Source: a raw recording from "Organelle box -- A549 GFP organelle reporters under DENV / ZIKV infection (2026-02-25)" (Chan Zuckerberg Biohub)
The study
Live A549 human lung adenocarcinoma cells, each well carrying one GFP-tagged organelle marker, were imaged in 3D every 6 h on a spinning-disk confocal in two uninfected wells, one Dengue virus well and one Zika virus well.

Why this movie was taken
It is one of 16 uninfected control fields (wells A5 and B5) for the GOLGA2 marker, here from well A5, for comparison with infected fields; it was not chosen for any event. Left: GFP-tagged GOLGA2, a Golgi apparatus marker, as a maximum projection that may not span the full cell depth, reduced in size, gamma 0.7, brightest parts may saturate. Right: label-free phase of the same field, one plane. Only a minority of cells on this plate appear to carry the tag. Scale 0.352 µm per pixel. Four frames, at 0, 6, 12 and 18 h after the first; cells can move, divide or detach unseen between them. Contrast is fixed; bleaching, drift and focus are uncorrected. Fields of one well may overlap and are not independent replicates.

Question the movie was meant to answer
Without virus, what do the Golgi reporter signal and the cells' number, shape and arrangement look like over 18 h, and do they change?

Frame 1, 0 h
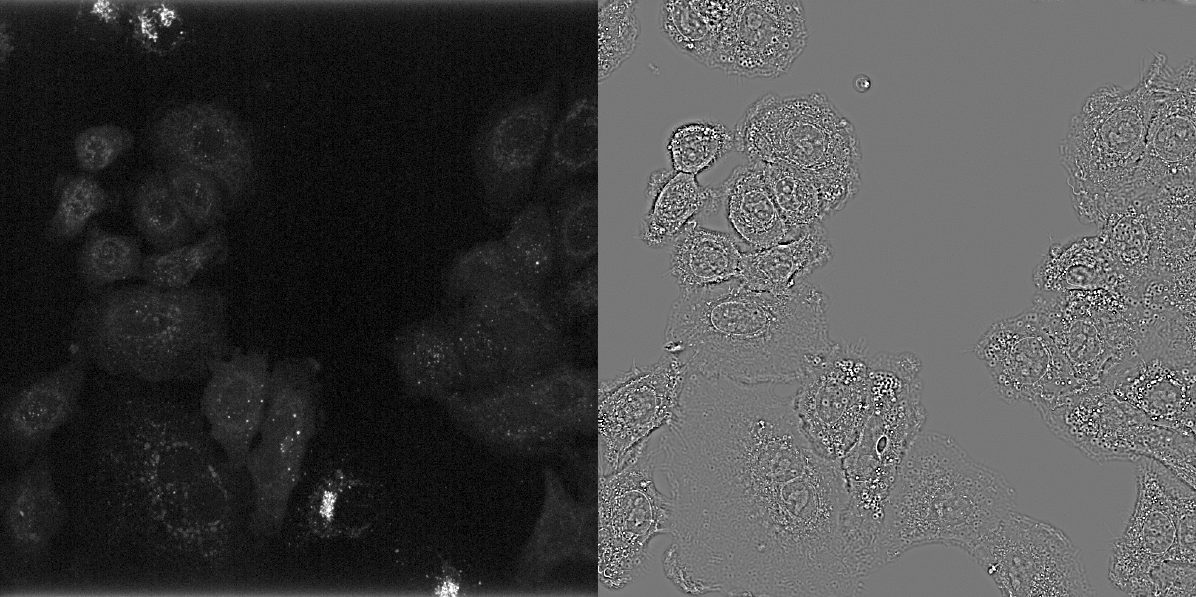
The A549 cells are epithelial-type lung carcinoma cells growing as loose islands, and the reporter follows GOLGA2 (GM130), a matrix protein on the cytoplasmic face of the cis-Golgi. From other work, GOLGA2 helps tether vesicles arriving from the ER and helps link stacks into a ribbon, which dynein and microtubules gather near the centrosome in interphase and which disperses in mitosis. Flaviviruses remodel ER membranes and send new virions out through the Golgi, so this uninfected field shows how much Golgi and cell arrangement vary without virus.

At the start, the cells are mostly spread and attached, with visible nuclei and granular cytoplasm, and cover about 60% of the field. They leave an open strip, 70–80 µm wide in its upper half, between two main islands, so there is room to migrate and divide. Only a few cells are strongly labelled, and their Golgi shapes differ. One near the lower island edge holds a compact mass against one side of its nucleus, whereas one at the top edge spreads an equally bright Golgi around its nucleus. In RPE1 cells a compact Golgi is typical of G1 and a nucleus-encircling one of G2 [PMC7290758], so cell-cycle stage may contribute. A very large, thinly spread cell already has two abutting nuclei, with GOLGA2 elements scattered around the pair. The other cells are weak: several, mainly in the right-hand island, show granular perinuclear rings, while many show only haze and puncta, from low expression or autofluorescence. Two cells beside the giant cell are already packed with refractile vesicles.

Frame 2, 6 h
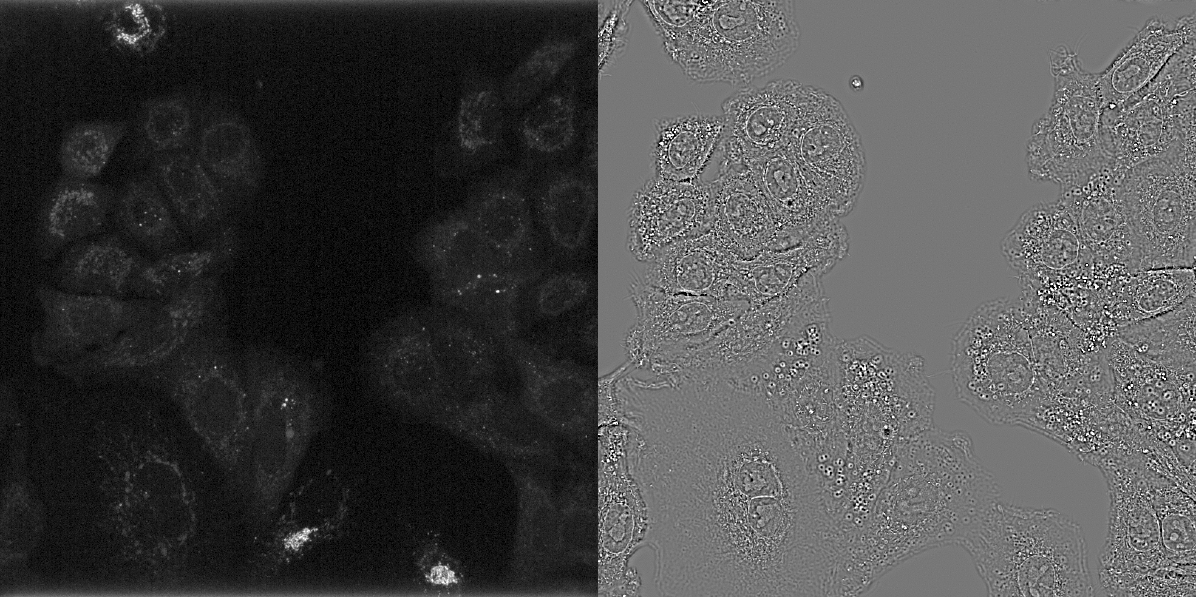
The islands spread and knit together over these 6 h, raising cell cover from about 60% to 70% of the field. The small, thick cells in the upper left island flatten and close most of the gaps between them, and the islands' facing edges push into the open strip, leaving about 8 µm at its narrowest, probably through lamellipodial spreading and migration. The cluster at that island's top now shows two nuclei where one large cell lay, so that cell may have divided unseen, though rearrangement would look similar. At the island's foot, two cells meet along a seam where one flat cell lay; either it divided or the neighbour that has left its place on the left moved in.

The strongly labelled cell near the lower edge keeps a compact Golgi mass, but this has moved around its nucleus. Smaller elements still trail along the nuclear rim, so the Golgi was probably carried with a repositioning centrosome or a turning cell, without lasting dispersal. The bright cell at the top edge keeps its Golgi wrapped around the nucleus, so the difference between the two lasts. Several upper-left cells now show granular perinuclear arcs where there was mostly haze, perhaps because flatter cells resolve better. In the giant cell, GOLGA2 elements outline more of the region around both nuclei. Its vesicle-rich neighbours spread and their existing refractile vesicles fan out, so such vesicles occur without virus.

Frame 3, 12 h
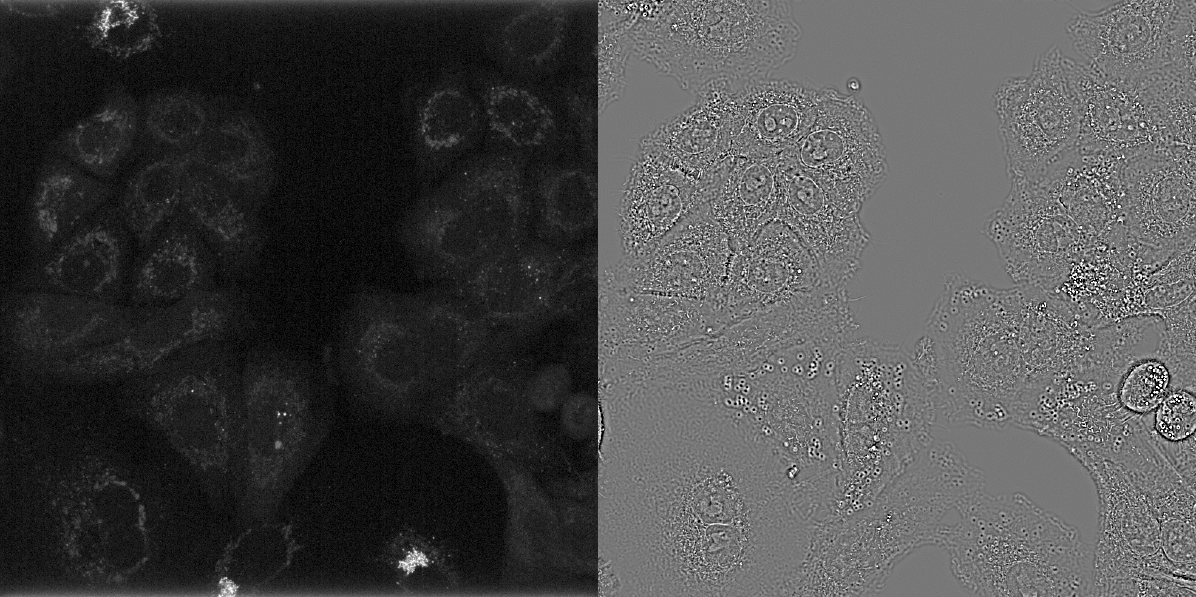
A cell in the right-hand island has probably just divided: two rounded, phase-bright cells, each about 17 µm across, now sit pressed together where a flat, vesicle-rich cell with a weak perinuclear GOLGA2 ring lay at 6 h. Both contain refractile vesicles like that cell's, as daughters would. Their GOLGA2 signal is mostly haze without a compact Golgi, which fits mitotic dispersal, but they are weakly labelled and out of the spread layer, so this is weak evidence. Two neighbours rounding separately would look similar. Meanwhile the islands keep spreading, and their thin leading lamellae now meet midway along the strip, cutting off an open gap of about 1,200 µm² below. The small island at the top edge has also joined the upper left island.

In the upper left island, the flattening cells' granular GOLGA2 arcs stand out more clearly around darker nuclei; the cells may be reorganising their Golgi, or thinner cytoplasm may simply give less haze. The two strongly labelled cells near the lower edge keep compact masses as they shift position, one now partly cut by the field edge, while the bright cell at the top edge keeps a spread perinuclear Golgi. The vesicle-rich cell's bright puncta and larger round body keep nearly the same arrangement for 6 h, suggesting long-lived lysosomes or inclusions rather than Golgi.

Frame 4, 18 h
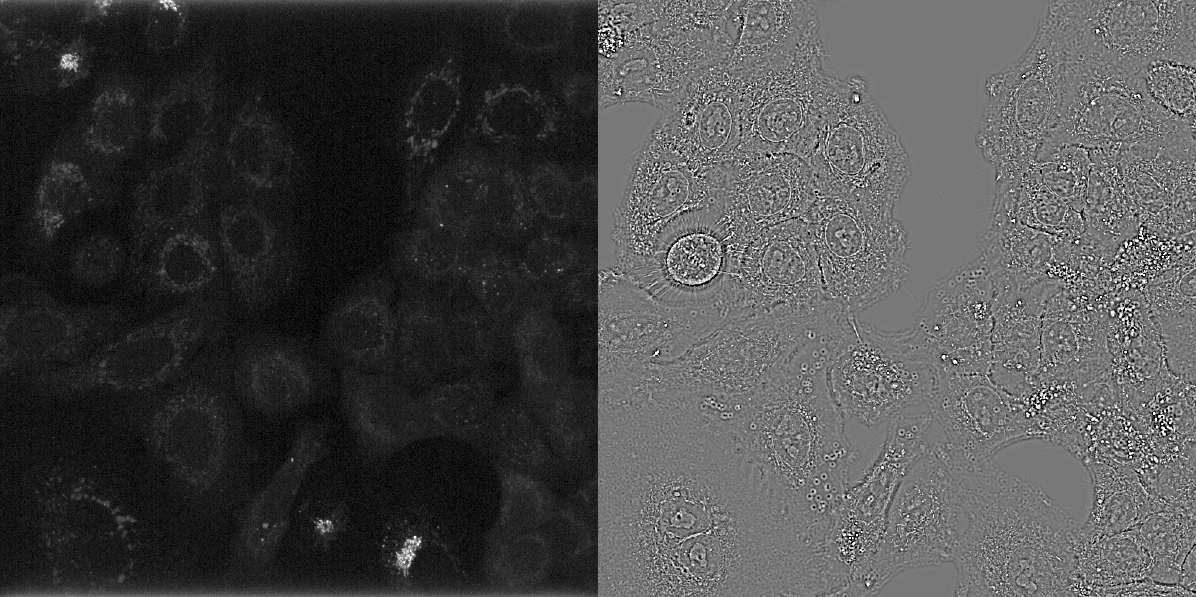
A cell at the left edge of the upper left island has probably entered mitosis: a flat cell with a perinuclear GOLGA2 arc lay there at 12 h, and a sphere about 20 µm across, held by radial retraction fibres, sits there now. Its GOLGA2 is a faint haze with a few specks, as expected when Cdk1 phosphorylates GM130 and vesicle fusion at the Golgi is suppressed [PMC6754406], while flat neighbours keep their rings. This is better evidence than the 12 h pair, although rounding also blurs the signal. That pair is no longer visible as rounded cells; two elongated, vesicle-laden cells lie nearby, so it probably respread.

The junction between the islands has broadened, the strip above it has narrowed to about 15–33 µm, and the enclosed gap below has shrunk by more than half. Where one vesicle-rich cell lay, there are now two vesicle-laden cells: a rounder one with a granular GOLGA2 ring, and a spindle holding the bright bodies, now spaced farther apart. The cell may have divided unseen, or it narrowed and another moved in. Of the compact Golgi masses near the lower edge, one keeps its size, while the mass beside the spindle is much smaller than the other bright cell's was at 6 h, so it may be a daughter, a different cell or a changed view. The giant cell keeps its two nuclei and scattered elements. Without virus, Golgi shape thus varies widely between cells, with no obvious field-wide change in this interval.

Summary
These A549 cells grow as an adherent epithelial sheet. They spread and probably migrate into open space and divide, while GOLGA2 reports the cis-Golgi, which from other work is gathered by microtubules in interphase and dispersed in mitosis. At 0 h, loose islands faced each other across an open strip, with small, thick cells in the upper left. By 6 h those cells had flattened and closed most of their internal gaps. By 12 h the islands had met midway through thin lamellae, enclosing a gap below, and a rounded pair in place of a vesicle-rich cell suggested recent division. By 18 h the junction had broadened and the gap had more than halved, while one upper-left cell had rounded with retraction fibres, probably in mitosis, with its GOLGA2 signal reduced to haze. Compact Golgi masses were present near the lower edge in every frame, while a bright cell at the top edge kept a spread perinuclear Golgi until at least 12 h; 6 h gaps leave individual identities uncertain. The giant cell kept scattered elements around its paired nuclei throughout.

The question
Largely answered for this field. Without virus, a few cells carry bright Golgi, compact in some and wrapped around the nucleus in others, while most are weak. The typical signal per cell area and the small fraction of bright area stay nearly constant over 18 h. Weak perinuclear rings exist from 0 h, chiefly in the right-hand island, and become clearer in the upper left island between 0 and 12 h; this may reflect flattening or focus rather than Golgi reorganisation. Cell cover rises steadily, from about 60% of the field through 70% and 79% to 87%, as cells flatten, become more continuous and probably increase through division and possible entry from outside. Two other uninfected fields, one from each well, also fill in. Clear rounding appears at 12 and 18 h. One field with few bright cells cannot define normal Golgi variation or division rate.

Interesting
1. Bright cells differ: those near the lower edge have compact masses, whereas one at the top edge spreads its Golgi around the nucleus, as the weak cells do. Reporter level alone therefore does not set Golgi shape. Cell-cycle stage could, since in RPE1 cells the Golgi is compact in G1 and encircles the nucleus by G2 [PMC7290758]; weak rings may be partly autofluorescence. The contrast is clear, its cause uncertain. Add a cell-cycle reporter, image untagged A549 identically, and stain for endogenous GM130.

2. The giant cell keeps two adjacent nuclei from 0 to 18 h with scattered GOLGA2 elements around them, and another uninfected field of this well shows a similar cell, though fields may overlap. Failed cytokinesis or cell fusion could have left extra centrosomes and several Golgi gathering sites. Two nuclei are near certain; the origin is a guess. Stain centrosomes and DNA, and image every 10 minutes.

3. Between 12 and 18 h, the vesicle-rich cell's place comes to hold a spindle-shaped cell with bright bodies and a rounder, vesicle-laden neighbour. The cell may have divided, passing the bodies to one daughter, or another cell may have moved in. Confidence is low. Track with a nuclear marker, and use lysosome and lipid dyes to identify the bodies and refractile vesicles.

